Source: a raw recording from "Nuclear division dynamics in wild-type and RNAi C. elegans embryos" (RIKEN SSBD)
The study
A collection of 3D time-lapse DIC recordings of early C. elegans embryos, either wild type (N2) or with one gene silenced by RNAi, made to measure nuclear division dynamics.

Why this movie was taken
It is one of many recordings in that collection and was not chosen for what it shows, so it may be uneventful. The record gives the silenced gene as tbx-33 (Y49E10.19); the sequence name Y49E10.19 is usually assigned to ani-1, so the target's common name is unsure. There is no fluorescent marker: contrast is label-free DIC. The six panels are six focal planes of the same embryo, 3.5 µm apart, in reading order, so a nucleus can pass from one panel to the next. There are 180 frames, 40 s apart, from 0 to 119.3 min of recording; time since fertilisation is not recorded. Stated scale 0.158 µm per pixel; frames were shrunk, and whether the scale allows for this is not said. Each frame was divided by its median brightness, so overall brightness changes are not informative. Thirteen frames are missing and appear black. Anterior is not marked. Material between or beyond the six planes is not seen sharply.

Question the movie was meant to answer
When and where do nuclei divide in this RNAi-treated embryo, and does this differ from wild type?

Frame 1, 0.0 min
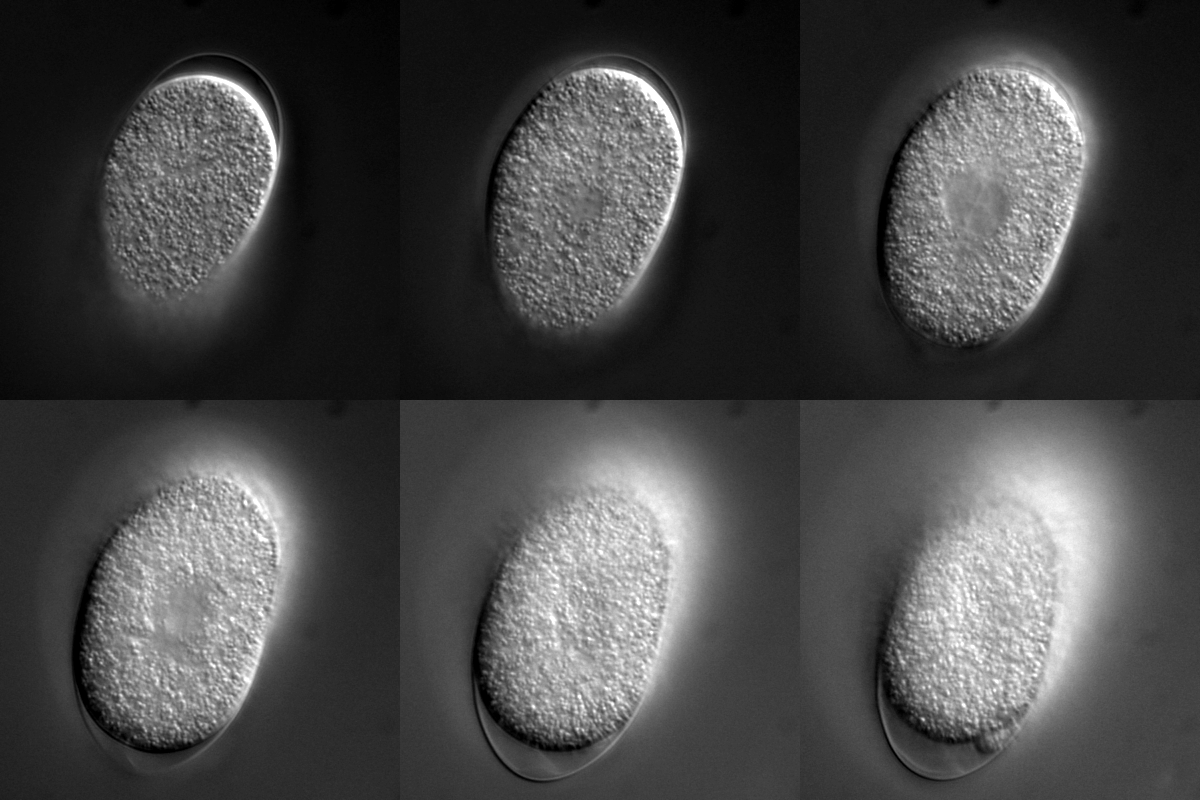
This is a one-cell C. elegans embryo, the zygote P0, inside its eggshell and near the start of its first mitosis. Yolk granules and other organelles roughen the cytoplasm in DIC, so nuclei and spindles, which exclude them, appear as smooth areas. Normally the egg and sperm pronuclei meet, move to the centre with their centrosomes and rotate onto the long axis. The spindle then shifts toward the posterior, giving a larger AB and a smaller P1 that divide out of step.

Here no furrow crosses the cell, and a single granule-poor zone lies near its centre, clearest in the third plane and fainter in the fourth. Faint lines crossing it are probably the envelopes of apposed pronuclei or early spindle structure; one frame cannot decide. A small granular body at one end in the deepest plane may be a polar body, which alone does not establish anterior.

The recording tests whether silencing Y49E10.19 changes the timing or position of divisions. If the target is ani-1, it encodes anillin, a cortical scaffold known from other work to support ruffling, pseudocleavage and asymmetric furrowing. The smooth cortex now is uninformative, because wild-type ruffling also subsides by this stage.

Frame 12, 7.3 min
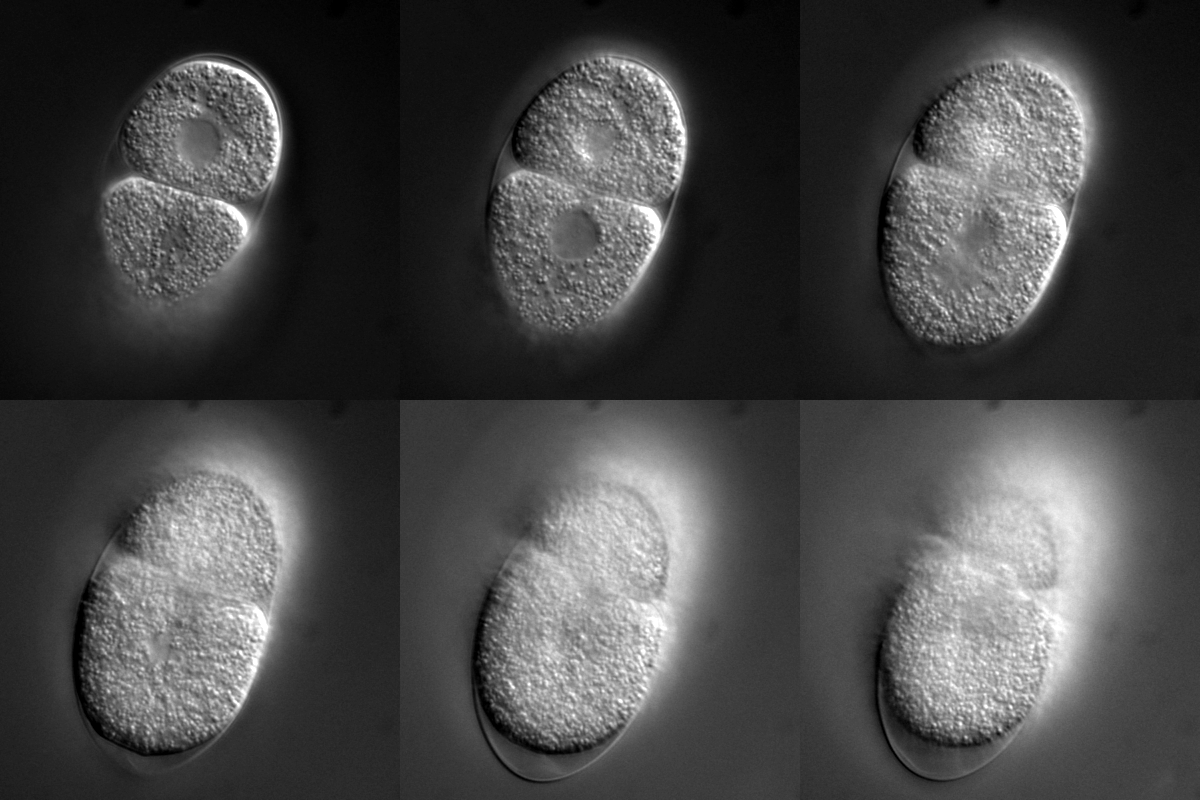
P0 completed its first mitosis and cytokinesis, producing two cells whose nuclei have reassembled. By 1.3 min a granule-poor spindle region had stretched along the long axis. At 2.7 min it was long, with granules aligned in rays around the poles, as expected of anaphase with astral microtubules. This timing makes an early spindle, near envelope breakdown, likelier at the start.

A furrow was indenting both flanks by 4.0 min and had separated the cells by 6.0 min. RhoA-driven actomyosin constriction normally powers this step, so the RNAi has not blocked it. The two-sided ingression alone cannot show anillin loss.

The spindle lay off-centre, away from the putative polar body, and the daughter beside that body looks larger in the middle planes. It is therefore probably AB, and the other P1, although the embryo's tilt complicates size comparison. By 7.3 min both nuclei are round and smooth, with no sign yet of the next mitosis.

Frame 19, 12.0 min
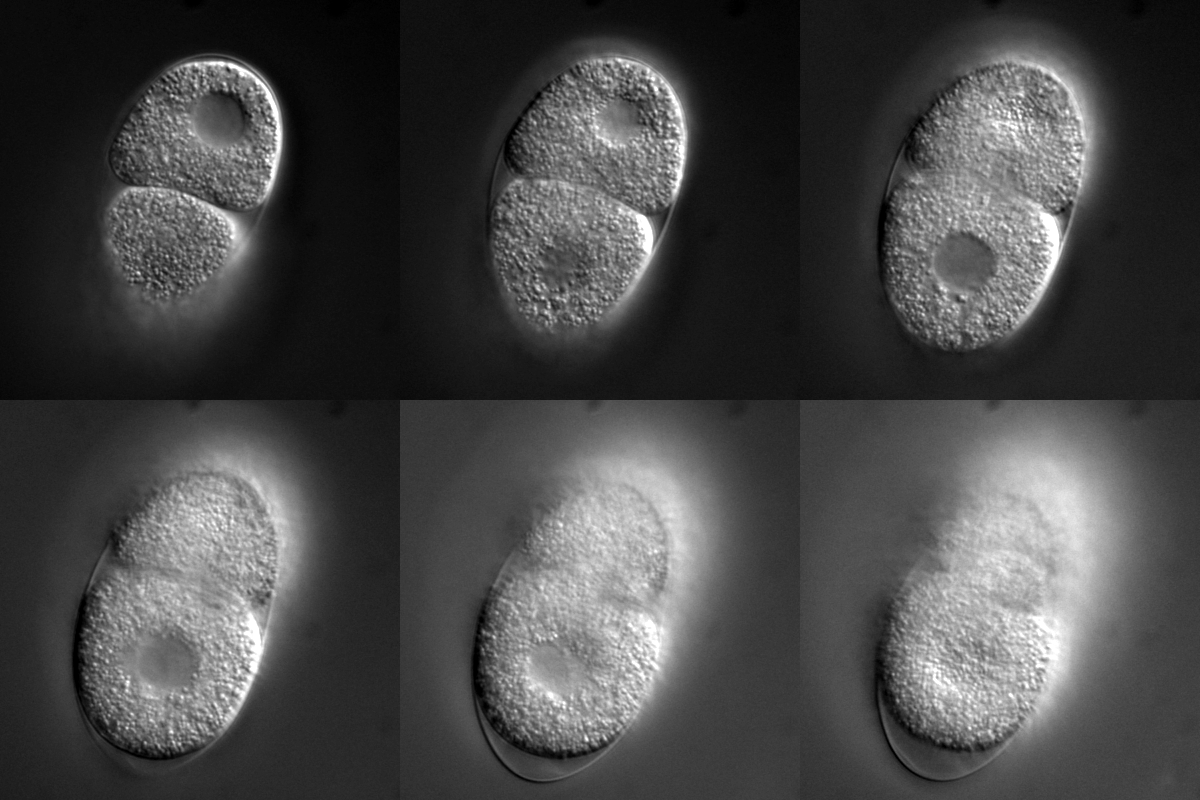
Both daughters remain in their second cell cycle, and their nuclei are moving and growing as they prepare for mitosis. Each nucleus is still round, smooth and sharply bounded at 12.0 min, so neither cell has visibly broken down its envelope. Their enlargement probably reflects nuclear import and DNA replication.

The putative AB nucleus travels away from the cell-cell contact and into deeper planes. A granule-poor patch lies ahead of it, adjoins it by 10.7 min, and is probably a centrosomal region whose microtubules, with dynein, draw the nucleus along. The putative P1 nucleus instead moves off-centre toward the outer cortex. This could accompany centrosome positioning, but no spindle axis can be read yet.

The contact bends from nearly straight to bulging into putative P1 in the shallow planes, while P1 spreads along the shell. Higher cortical tension in AB before mitosis could cause this, weakly supporting the tentative identities; tilt and pressure are alternatives. No division-timing difference can yet be judged.

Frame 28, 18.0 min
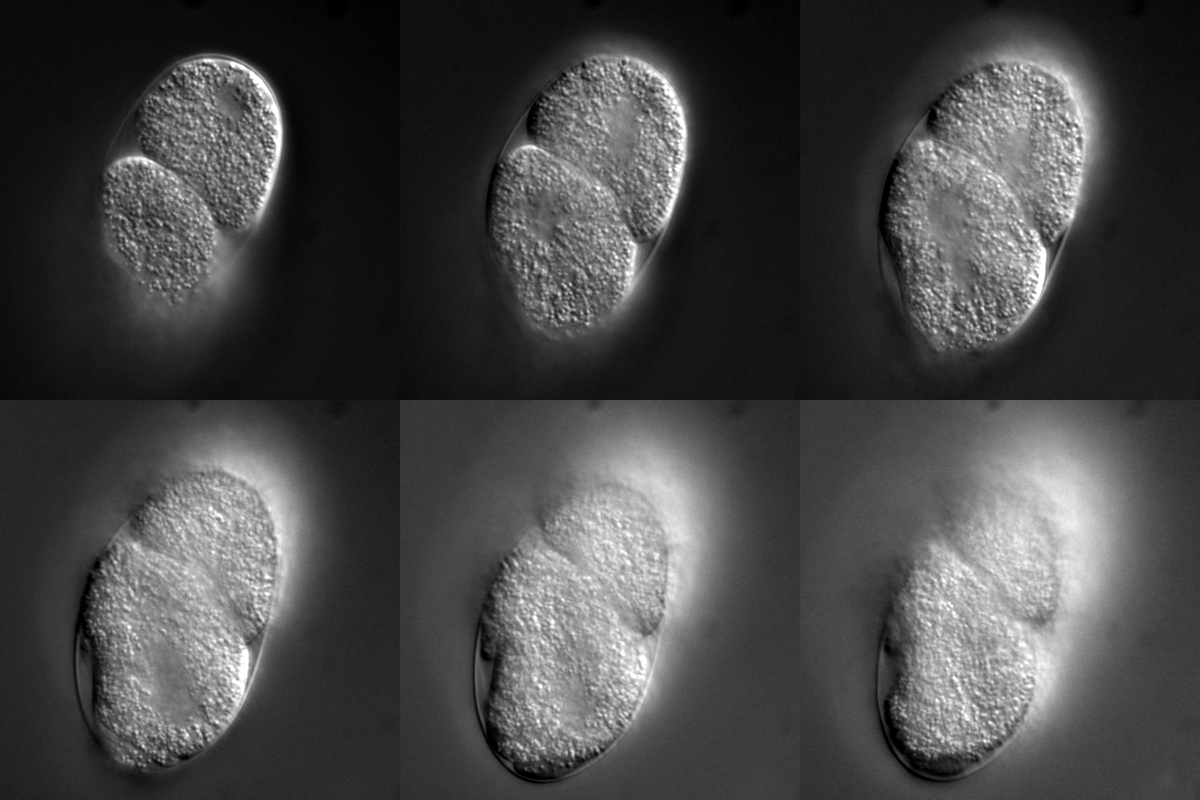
Both cells have entered mitosis, with the putative AB cell leading. Its nucleus first swings back toward the cell's middle and contact side, then loses its sharp boundary between 14.7 and 16.0 min, indicating envelope breakdown. By 18.0 min granule-poor regions lie toward opposite ends of this cell and in different planes, so its spindle is probably tilted and in anaphase. The other nucleus recentres, remains round at 16.0 min and becomes indistinct by 17.3 min. This lag of roughly 1–2 min supports the AB/P1 assignments and resembles wild-type asynchrony.

The shape change is abrupt: after 16.0 min the contact tilts strongly, AB lengthens, and its free surface becomes lobed, with an indentation along one flank in the deeper planes by 18.0 min. Spindle elongation within the confining shell and anaphase cortical contractility probably drive this skew, which wild-type AB also shows. The indentation may be an early furrow, but no partition is visible, and neither feature demonstrates anillin loss.

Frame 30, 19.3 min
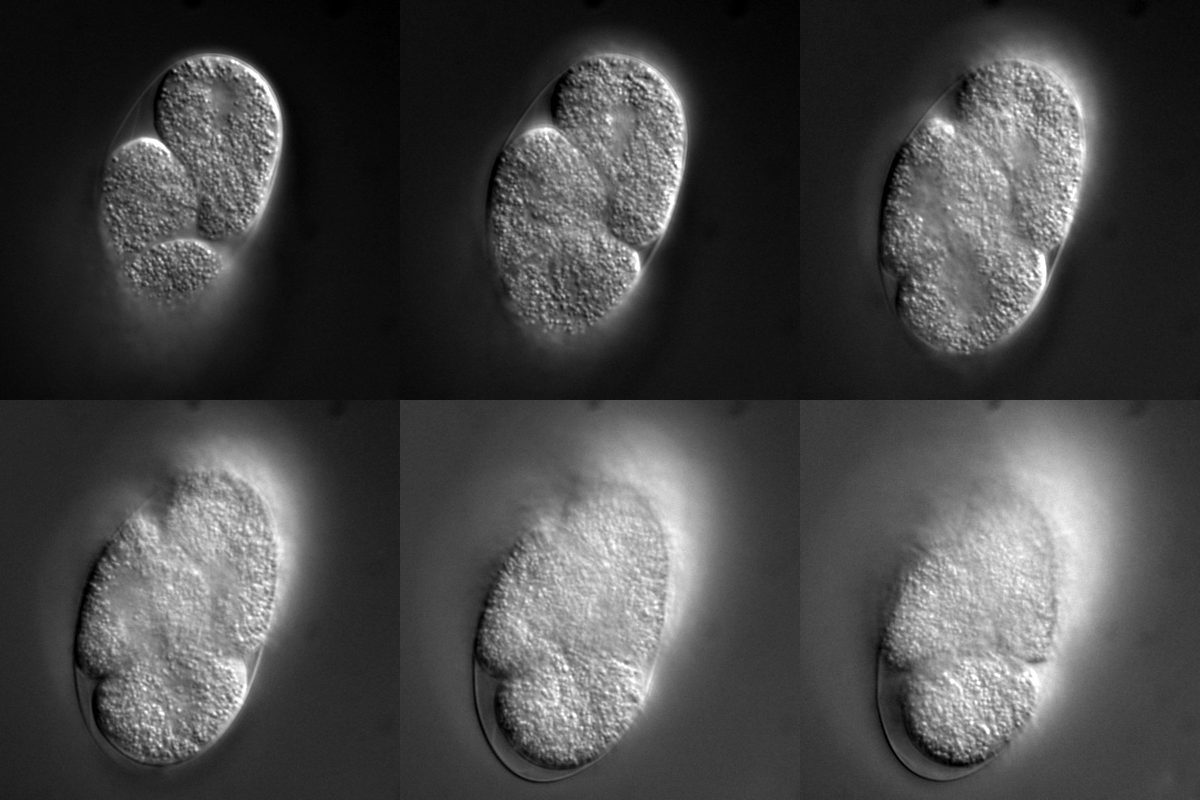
The putative AB cell is now dividing, which confirms that the indentation seen at 18.0 min was an early furrow. By 18.7 min the furrow deepens on the outer flank and pinches off a lobe at the end away from P1. By 19.3 min a boundary separates the two lobes in the shallowest and deepest planes. The middle planes still show a granule-poor bridge between the two pole regions, so closure at the core, around the spindle midzone, is probably incomplete.

This cleavage carries one future daughter along P1's flank, starting the skewed packing that normally makes the diamond-shaped four-cell embryo; that daughter is probably ABp and the other ABa. The furrow was obvious first on the outer flank, but contact with P1 could bias it, so it cannot test anillin loss.

P1 remains undivided. Its elongated granule-poor zone lies along the cell's length and suggests a spindle, with no furrow yet, so AB keeps its lead.

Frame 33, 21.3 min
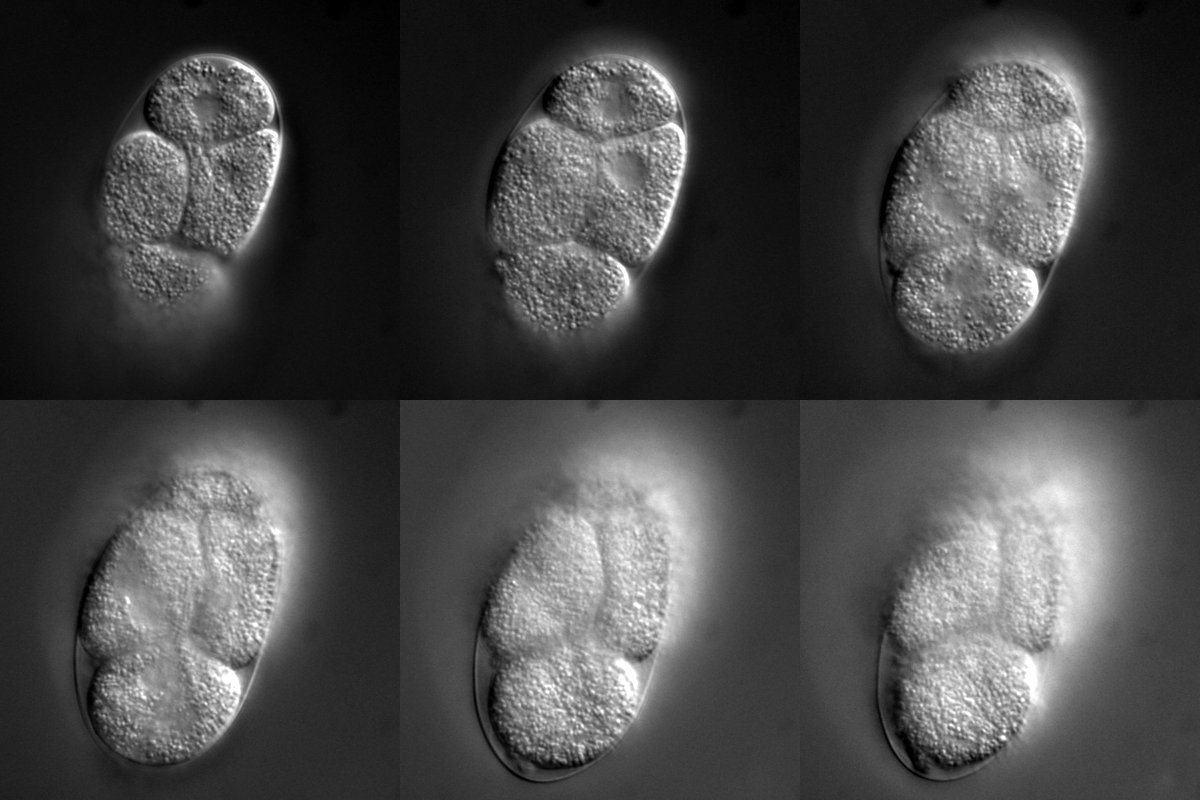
P1 has now divided, bringing the embryo to four cells. Its furrow appears by 20.0 min, about 2 min after AB's. A partition crosses the deeper planes first, while P1's daughters stay joined in the shallowest plane at 20.7 min and are largely separated by 21.3 min. This closing order could mean one-sided ingression, but the deep planes probably cut only P1's edge because the embryo is tilted, so it does not test anillin.

Granule-poor areas mark probable re-forming nuclei in P2, the end daughter, and in EMS, which lies beside ABp and looks larger. The ABa–ABp partition now extends through the middle planes, so that division is nearing completion too.

The four cells form the expected diamond, with ABp touching both EMS and P2. In wild type, P2 signals through Notch to ABp and through Wnt to EMS; signalling is not visible here. Division order and geometry so far look wild-type-like.

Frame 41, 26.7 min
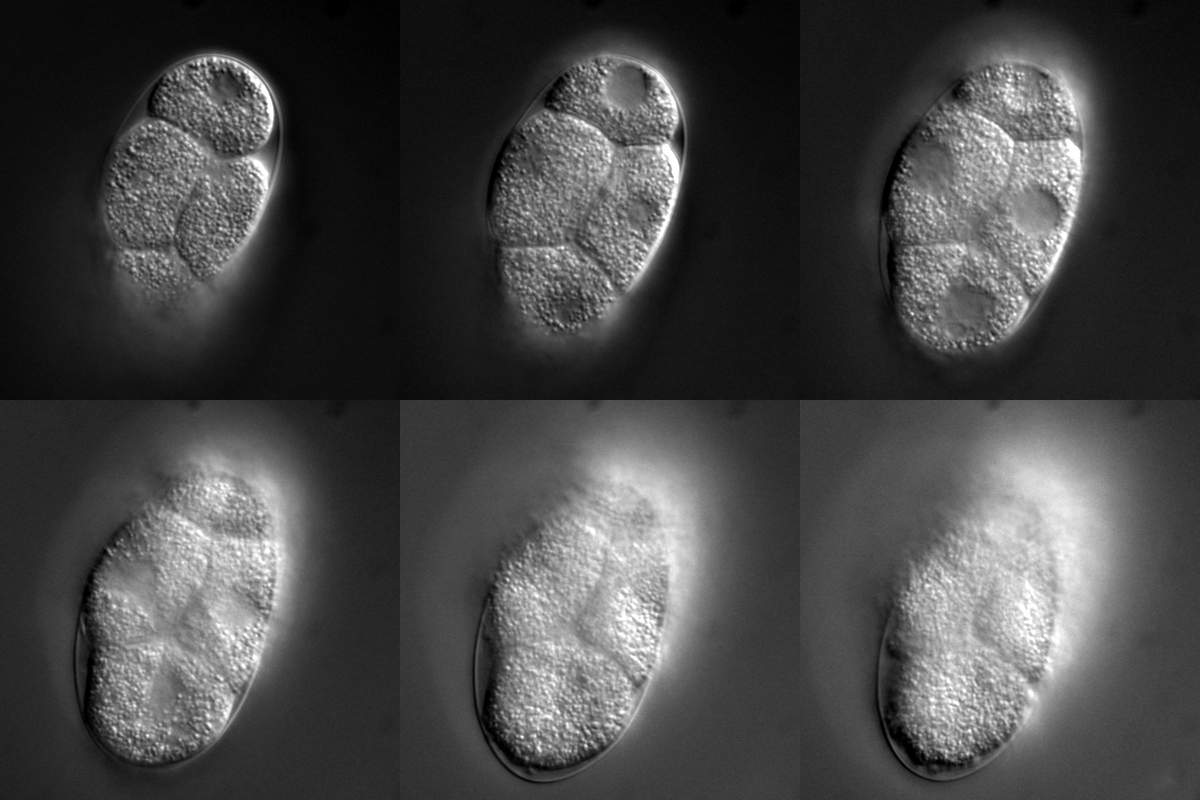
All four cells have completed division and are in interphase, rebuilding their nuclei for the next round. The poorly defined granule-free areas of 21.3 min have become larger, rounder nuclei in all four cells. No envelope breakdown or spindle is visible. The cell boundaries persist, so these furrows have not regressed, a useful point if anillin is the target.

The nuclei also move. EMS lies along one flank; its nucleus re-forms near its sister P2, then travels toward mid-cell and into deeper planes. ABp lies on the opposite flank, and its nucleus shifts from near its sister ABa toward P2 and the outer cortex. P2's nucleus moves away from the EMS contact. Centrosome-associated microtubules and dynein probably drive these movements. EMS may be preparing for Wnt-dependent spindle alignment, but no spindle axis is visible.

ABa loses its rounded shoulders and spreads against its neighbours, while ABp bulges toward P2 and the EMS–ABp contact slants. Post-cytokinetic cortical relaxation and adhesion probably allow this tighter packing. ABp still touches both EMS and P2, so wild-type-like contacts persist.

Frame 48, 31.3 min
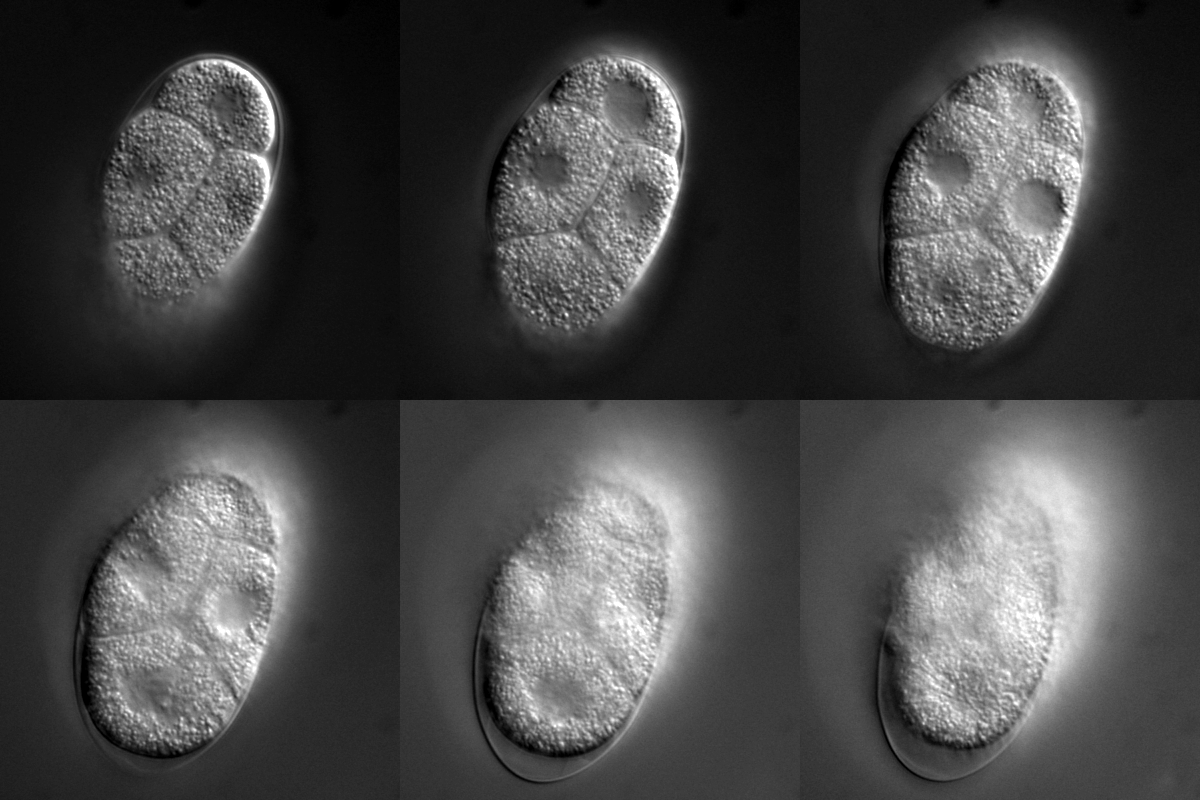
All four cells remain in interphase: their nuclei are still bounded and most have grown, with no furrow. ABa's nucleus sinks from the middle into deeper planes and loses some sharpness. ABp's nucleus leaves the outer cortex, recentres and becomes distinct in shallower planes, while EMS's stays near its outer flank and becomes larger, rounder and sharper. Centrosome-based pulling on microtubules probably drives this repositioning; enlargement fits continued import and DNA replication.

The cells also pack more tightly, mostly after 30.0 min. A notch at the outer ABp–ABa junction, still obvious then, fills in by 31.3 min, and ABp's dome against P2 flattens in the third plane. Lower cortical tension plus adhesion could explain this. ABa meanwhile draws back from the shell at its deep end, so movement of the whole embryo may contribute.

The AB daughters already look late. About 13 min have passed since AB's furrow appeared. In two wild-type embryos of this collection, ABa and ABp were cleaving, or ending their mitosis, 13–15 min after AB's furrow, while EMS was still in interphase. Here ABp's nucleus is still bounded and EMS's looks at least as advanced.

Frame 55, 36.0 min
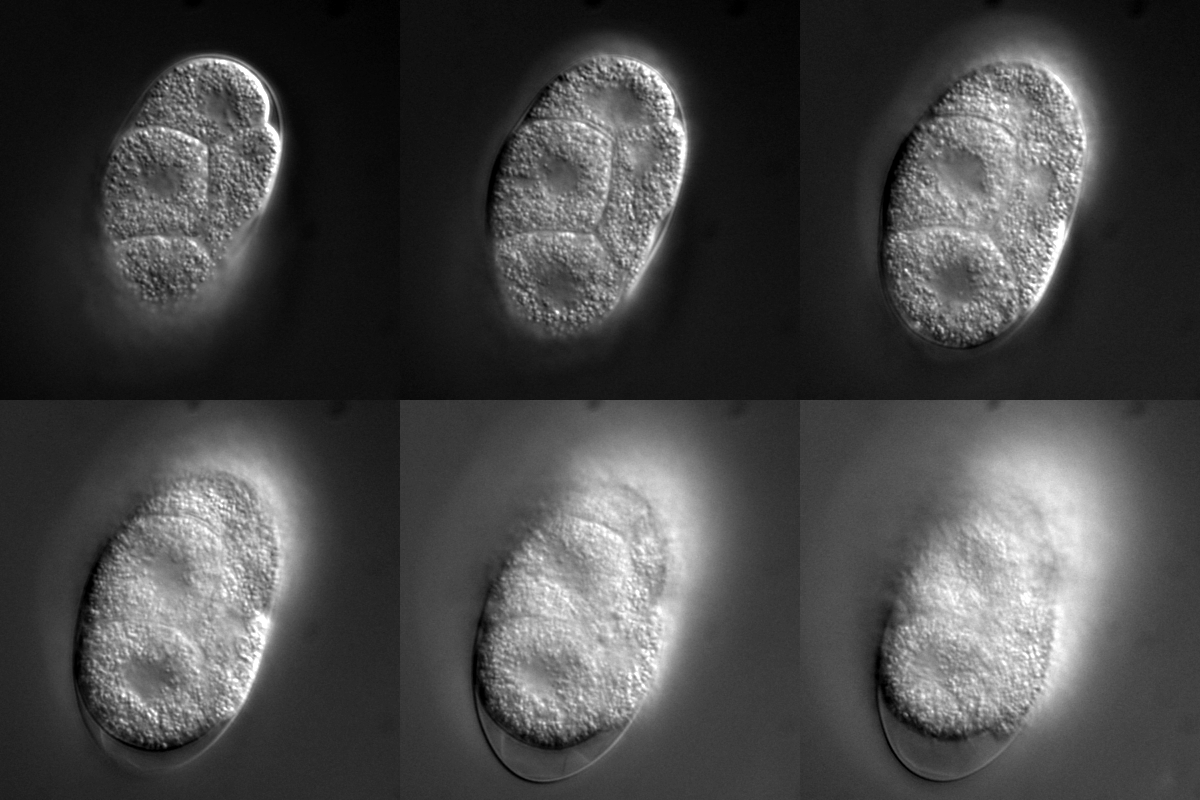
EMS enters mitosis first, or at least no later than the AB daughters, reversing the usual order. Its large nucleus loses its outline between 32.7 and 33.3 min, its granule-poor zone stretches and thins by 34.7–35.3 min, and at 36.0 min a notch cuts the flank in the deeper planes, within EMS, probably its cleavage furrow. ABa and ABp lose their crisp nuclear edges at about 33–34 min. Granules then radiate around smooth zones that run through several planes, as expected of spindles seen end-on, but neither cell has a furrow. P2's nucleus is still intact. In two wild-type embryos of this collection, ABa and ABp cleaved while EMS still had a round nucleus. The change lies mainly in AB: its daughters are slow, whereas EMS enters mitosis about as long after P1's division as in wild type.

The P2–EMS partition, visible at 33.3 min, is gone from the sharp middle planes by 34.7 min, and at 36.0 min only an outer notch marks it. These are P1 sisters, so furrow regression is conceivable. But a wild-type embryo at this stage also shows only a notch there, so an oblique membrane is the likelier reason, and no division need have been lost.

